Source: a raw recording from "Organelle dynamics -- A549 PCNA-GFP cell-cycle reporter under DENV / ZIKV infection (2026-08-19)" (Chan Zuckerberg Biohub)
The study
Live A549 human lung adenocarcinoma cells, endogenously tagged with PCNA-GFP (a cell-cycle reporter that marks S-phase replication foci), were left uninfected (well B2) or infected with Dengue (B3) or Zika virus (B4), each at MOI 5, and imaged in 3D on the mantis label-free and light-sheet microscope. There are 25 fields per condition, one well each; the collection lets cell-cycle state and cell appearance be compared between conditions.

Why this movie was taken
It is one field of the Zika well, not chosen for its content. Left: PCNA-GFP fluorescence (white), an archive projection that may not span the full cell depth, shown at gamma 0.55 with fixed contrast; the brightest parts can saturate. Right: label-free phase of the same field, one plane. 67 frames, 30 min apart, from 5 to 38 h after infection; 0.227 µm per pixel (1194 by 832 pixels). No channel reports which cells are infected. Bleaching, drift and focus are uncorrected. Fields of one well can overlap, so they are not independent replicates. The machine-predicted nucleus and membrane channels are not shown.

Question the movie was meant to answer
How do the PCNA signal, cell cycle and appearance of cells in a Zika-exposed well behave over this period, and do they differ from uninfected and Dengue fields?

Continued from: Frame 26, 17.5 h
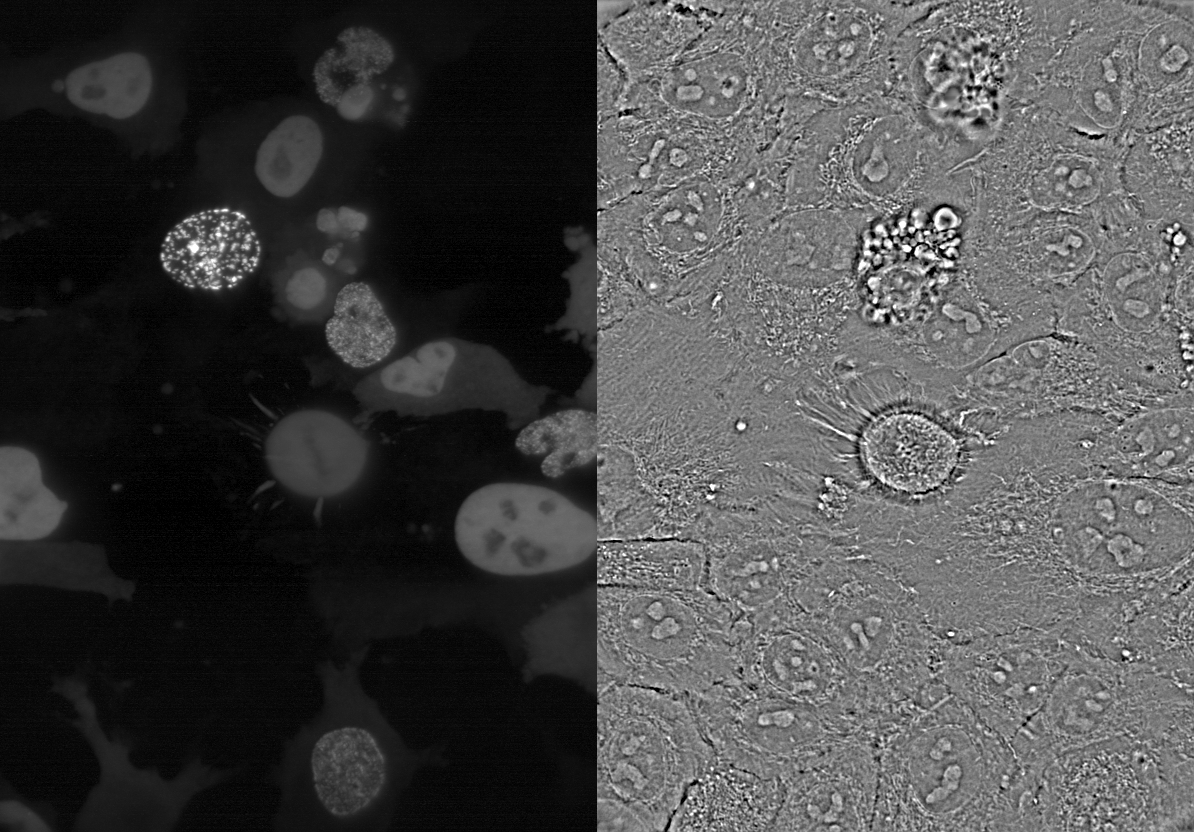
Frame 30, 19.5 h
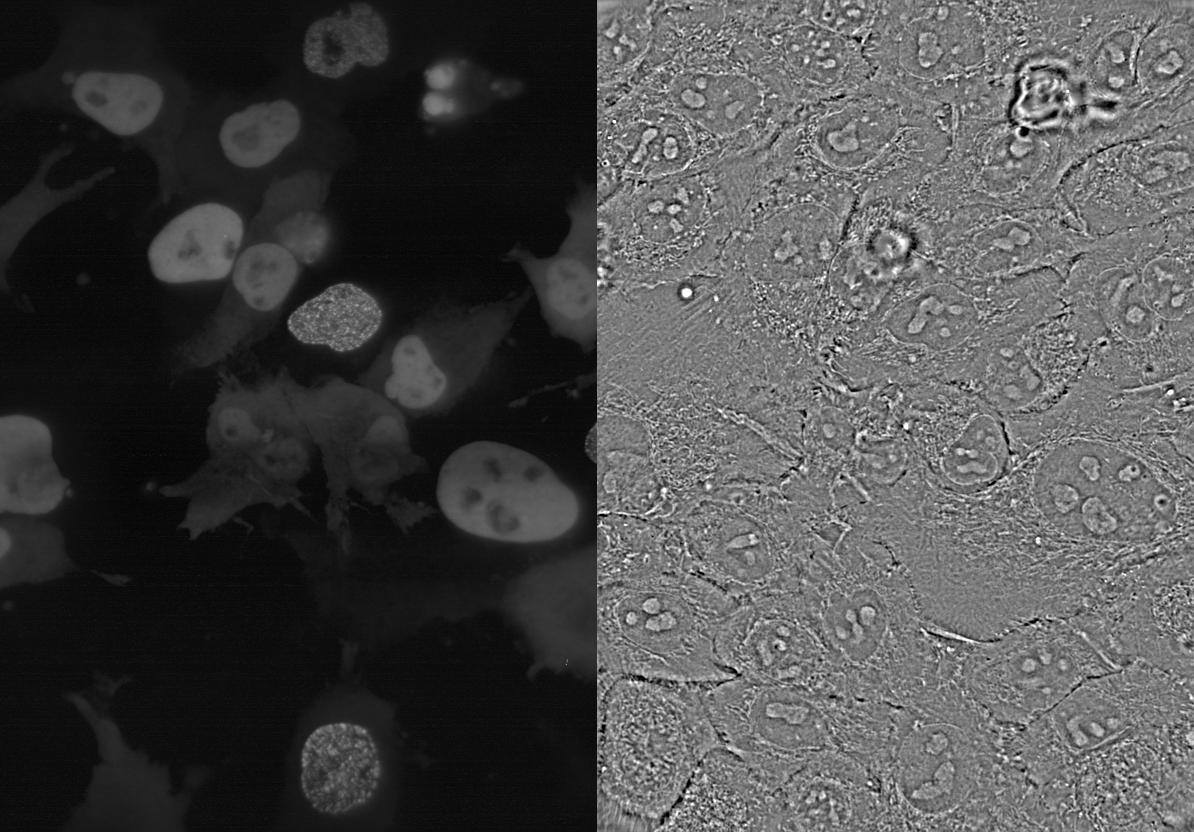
The surviving cells keep cycling. The metaphase cell divided by 18.0 h into two ruffled daughters, which spread while PCNA returned to their nuclei, still faintly at 19.5 h. At least one daughter appears to have two nuclear lobes or bodies, possibly from imperfect segregation, though young nuclei can be lobed. At the edge, the earlier ruffled cell has flattened and refilled a clear nucleus, confirming mitotic exit.

The left-hand nucleus lost its large late-S clusters between 18.0 and 18.5 h, about 13 h after its foci appeared. Its last pinpoints faded by 19.5 h, leaving bright, even PCNA as expected in early G2. Like the collapses near 9 and 14.5 h, this one suggests rapid clamp unloading when replication finishes. The lower nucleus's foci are strengthening, so its S phase continues.

The retracted young daughter had re-spread by 18.0 h and its nucleus enlarged, so its retraction was temporary. Beside it, the apoptotic fragments have condensed and dimmed, suggesting breakdown or leakage, perhaps after engulfment. The other corpse is also compacting. No new death is evident.

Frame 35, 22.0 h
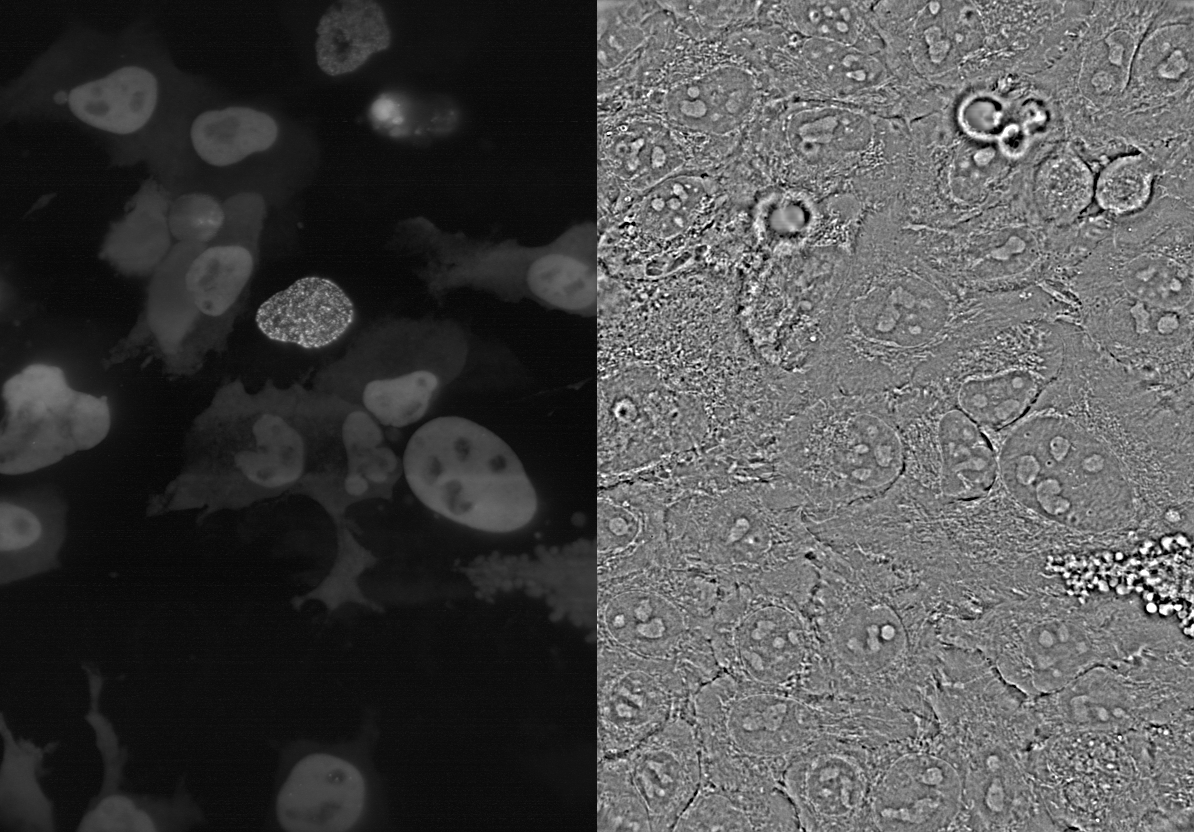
Replication, G2 and mitosis are still running in sequence, though one more cell appears to be dying. The left-hand nucleus, which finished S at about 18.5 h, lost its boundary by 20.5 h as PCNA spread through the cell. That cell rounded by 21.0 h, and two ruffled bodies, probably its daughters, lay there by 22.0 h. Its G2 was therefore only about 2 h, which argues against a general G2 block. The lower nucleus gathered its foci into bright clusters by 20.5 h, then lost nearly all of them by 21.0 h, so it has probably finished S.

PCNA-dark cells also divide: one went from a metaphase plate to paired daughters within 30 min.

The 18 h daughters' nuclei are refilling and both are misshapen. The one that showed two bodies at 19.5 h is now a single lobed nucleus; its sister, next to the large nucleus, has a small separate body. Missegregation is possible in either, but young nuclei are often irregular.

At the edge, a cell with cytoplasmic PCNA abruptly broke into refractile blebs by 22.0 h, consistent with apoptosis; Zika's role is unknown. The two large nuclei remain even, though the left one's outline has become irregular.

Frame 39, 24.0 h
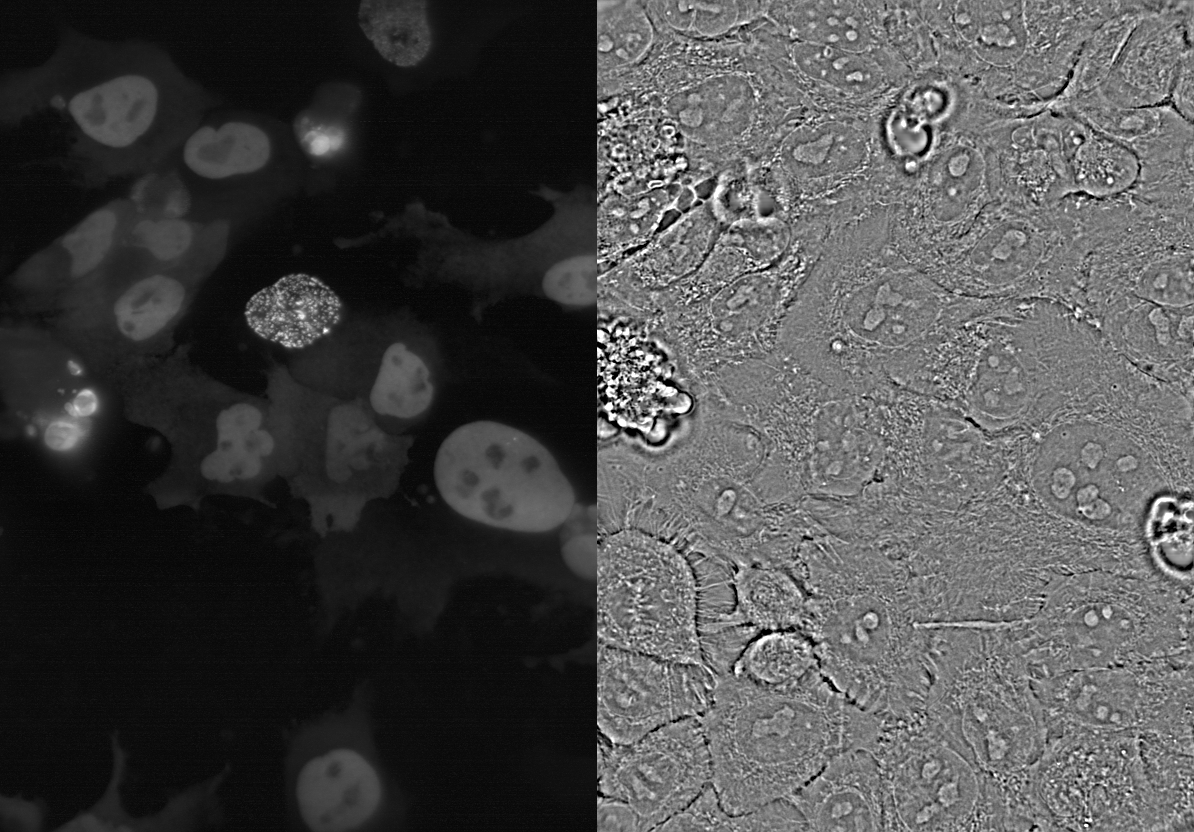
Death and division continue side by side, and death now takes cells with and without reporter. The large even nucleus at the left edge, irregular in outline, held together until 23.0 h. By 23.5 h its cell had collapsed into a mass of blebs holding bright, rounded PCNA fragments, consistent with apoptosis, so one of the two long-even nuclei ended in death without visible replication or mitosis. At 24.0 h a PCNA-dark cell at the upper left also broke into blebs. The earlier blebbing cell has compacted. None of these deaths can be assigned to Zika.

The central S-phase nucleus is advancing: its dense, fine foci have become fewer and brighter with some larger clusters, as in mid-to-late S. The 22 h pair refilled their nuclei with PCNA from 22.5 h, confirming division. A PCNA-dark cell was rounded on retraction fibres at 23.5 h and is now two daughters; its neighbour has a metaphase plate.

The two 18 h daughters are diverging. One keeps a bright lobed nucleus. In its sister, the small body has merged into a folded nucleus that dimmed by 24.0 h while the cell stayed flat, an early hint of poor nuclear retention.

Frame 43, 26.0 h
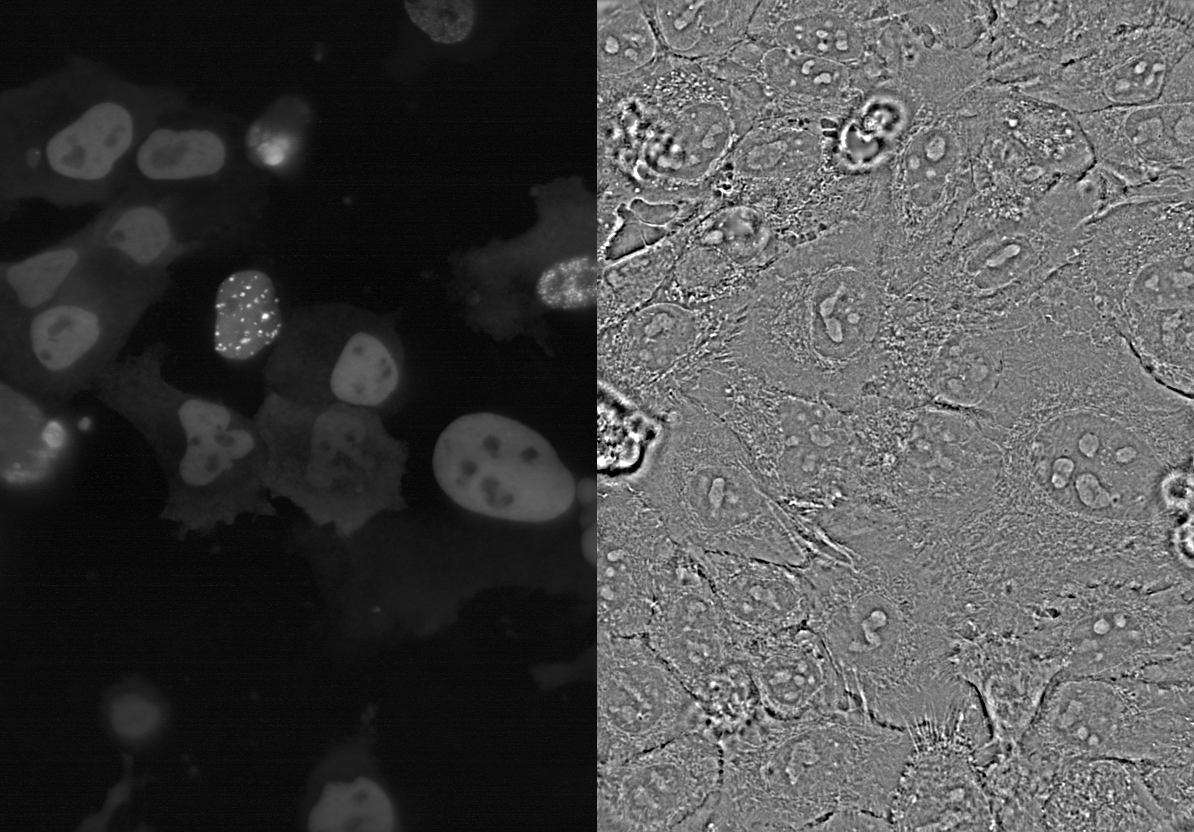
The central cell has almost finished copying its genome, about 14 h after its foci appeared, while another is starting. In the central nucleus, PCNA foci became coarser and more widely spaced through 25.5 h, then most vanished by 26.0 h. Only scattered bright points remain, over a nucleoplasm that has brightened, which fits clamps returning to the soluble pool with a few late domains still replicating. This repeats the earlier pattern of gradual coarsening followed by collapse within about 30 min.

At the right edge, a nucleus still even at 25.5 h has distinct foci at 26.0 h, so it has probably entered S. The nucleus at the top is still finely speckled, 12 h after it entered S.

One 18 h daughter has lost its nuclear hold on PCNA: the nucleus was about three times brighter than the cytoplasm at 23.5 h and is nearly level with it now, in a flat, spread cell. A leaky envelope or failed import would explain this without mitosis. Its lobed sister retains PCNA.

Near the bottom, a narrow PCNA-dark cell had a chromosome plate at 25.5 h and has probably divided. The PCNA-positive cell there, even since 21 h, is retracting. The left-edge apoptotic cell has compacted while diffuse PCNA persists around its fragments. A hazy, round PCNA-positive body newly seen at lower left could be a detached cell or debris. The remaining large nucleus is unchanged.

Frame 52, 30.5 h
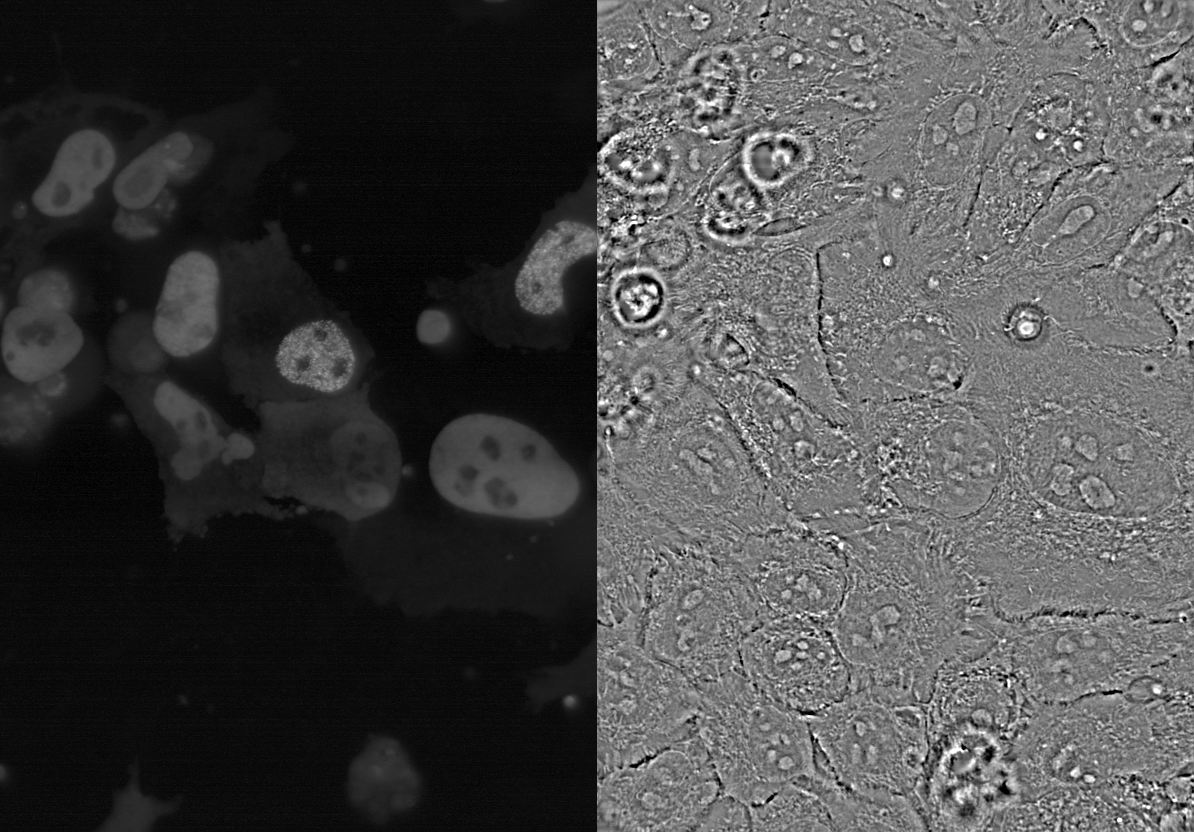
Death is becoming more frequent among the PCNA-expressing cells, but replication continues beside it. In the upper-left cluster, one nucleus, probably a daughter of the 22 h pair, turned ragged by 28.0 h as its cell retracted; rounded, PCNA-filled bodies lay there by 29.0 h, consistent with apoptosis. At the lower edge, a PCNA-positive cell was blebbing by 27.5 h, and still is, with hazy PCNA and no clear nucleus. It is probably the retracting cell that finished S at about 21 h. If so, it stayed some 6 h in G2, longer than any other cell followed here, and began blebbing with its nucleus intact, without mitosis; it is probably dying. Zika remains only one possible cause.

The central nucleus finished S by 26.5 h and has stayed even for 4 h without rounding, slightly longer than earlier G2 estimates. Its lower neighbour entered S, going from even at 27.0 h to dense foci by 28.0 h. The right-edge nucleus keeps replicating, confirming its entry. The top nucleus drifted out of view with its foci still present, after about 16 h.

A PCNA-dark cell rounded at 27.0 h and was no longer round by 27.5 h, probably having divided. The lobed 18 h daughter has a small PCNA-positive body from 28.5 h, either a nuclear bud or a micronucleus. Its sister survives with PCNA spread almost evenly between nucleus and cytoplasm.

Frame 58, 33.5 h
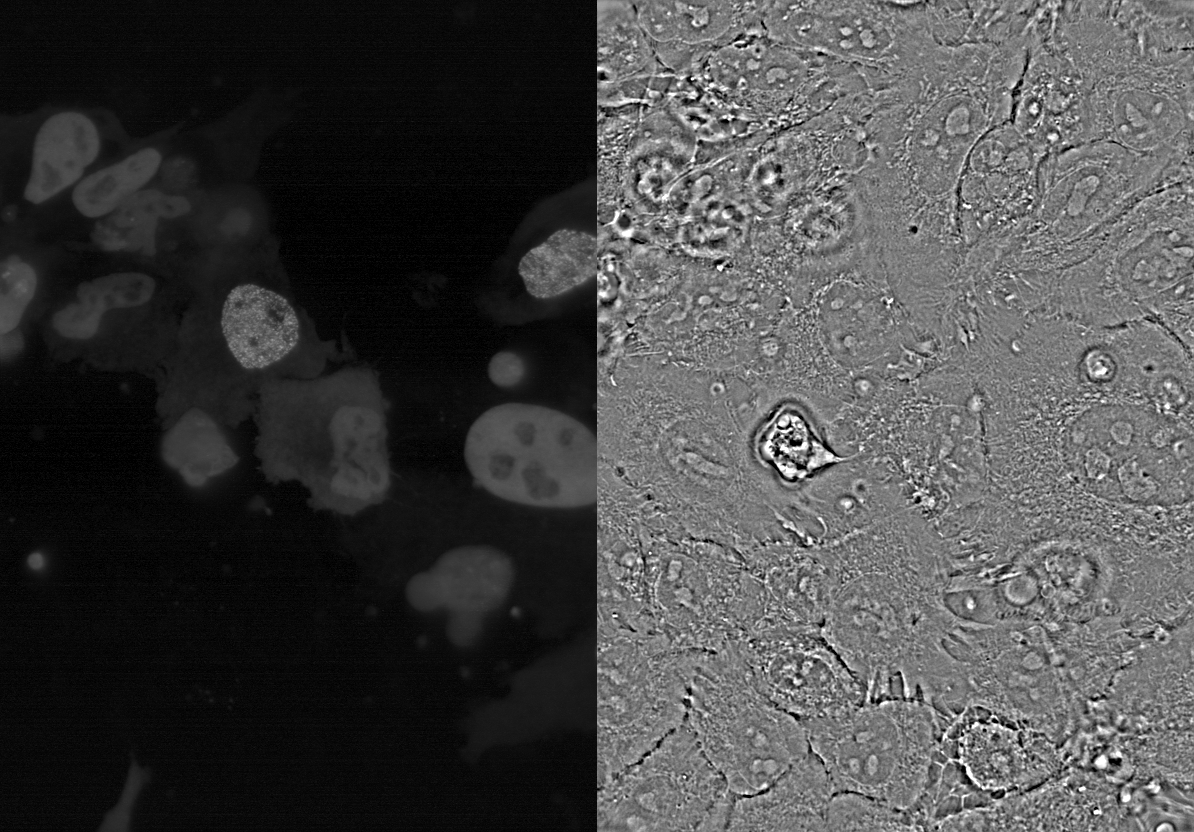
One cell divides and others die in this interval. The central G2 cell rounded and released PCNA from its nucleus between 30.5 and 31.0 h, putting its G2 at about 4.5 h, a little longer than most before it. Two PCNA-positive bodies were present by 31.5 h, and their re-forming nuclei are visible now, both misshapen.

The cell with the lobed nucleus followed a different course. Its PCNA-filled bud swelled on a stalk by 31.5 h, PCNA spread into the cytoplasm by 32.0 h while the cell was still flat, then it broke into blebs by 32.5 h and shrank to a compact remnant by 33.5 h. Losing nuclear retention without mitotic rounding suggests envelope rupture at or before the start of apoptosis. Yet its sister has shown similar leakage since about 26 h and is alive beside it, so leakage alone need not kill. Zika's role remains unknown.

In the left-hand cluster, the nucleus of a cell born near 12 h was smooth at 31.0 h and had broken into bright clumps by 32.5 h, probably apoptosis. A PCNA-dark cell near the lower edge broke into blebs at 31.0 h.

The two S-phase nuclei still carry dense foci, after about 5.5 and 7.5 h, and the large nucleus stays even. The blebbing cell from the lower edge shifted some 30 µm within 30 min and lies hazy and lobed with no re-formed nucleus, so it is probably detached and dying.

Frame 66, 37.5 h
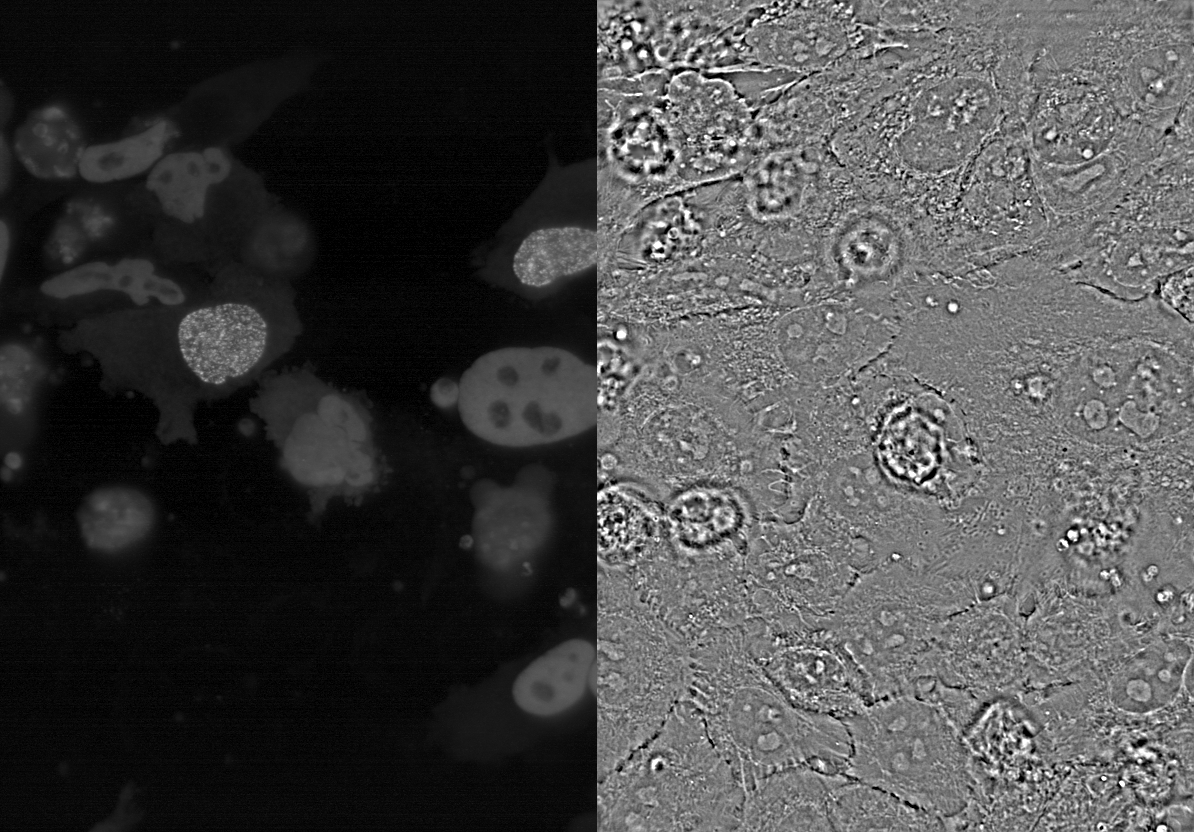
The survivors now seem to be dealing with corpses while deaths, replication and some division continue. The compact remnant of the lobed cell rounded by 34.0 h and moved against the neighbouring flat cell, which is its own sister from the 18 h division, the one with the weak nuclear PCNA contrast. By 36.0 h it sat beside the sister's irregular nucleus and by 37.5 h overlapped it, as the flat cell contracted. Engulfment is plausible, since epithelial cells elsewhere clear apoptotic neighbours, but the projection cannot exclude a corpse lying on top.

In the upper-left cluster, an even nucleus bent by 34.0 h and was a smaller, rounded body with bright clumps by 34.5 h, probably apoptotic. PCNA-dark cells die too: one at the left edge broke into blebs at 35.5 h, and a long-retracted one near the bottom turned granular at 36.0 h and fragmented. The long-blebbing cell never re-formed a clear nucleus and is now coarsely granular, so it is probably dying. Another PCNA-dark cell narrowed at 36.5 to 37.0 h and flattened again by 37.5 h, consistent with mitosis.

The two S-phase nuclei show more distinct foci, but no late-S collapse after about 9.5 and 11.5 h. The 31 h daughters keep misshapen, even nuclei. The large nucleus remains even. This field alone cannot attribute these outcomes to Zika.

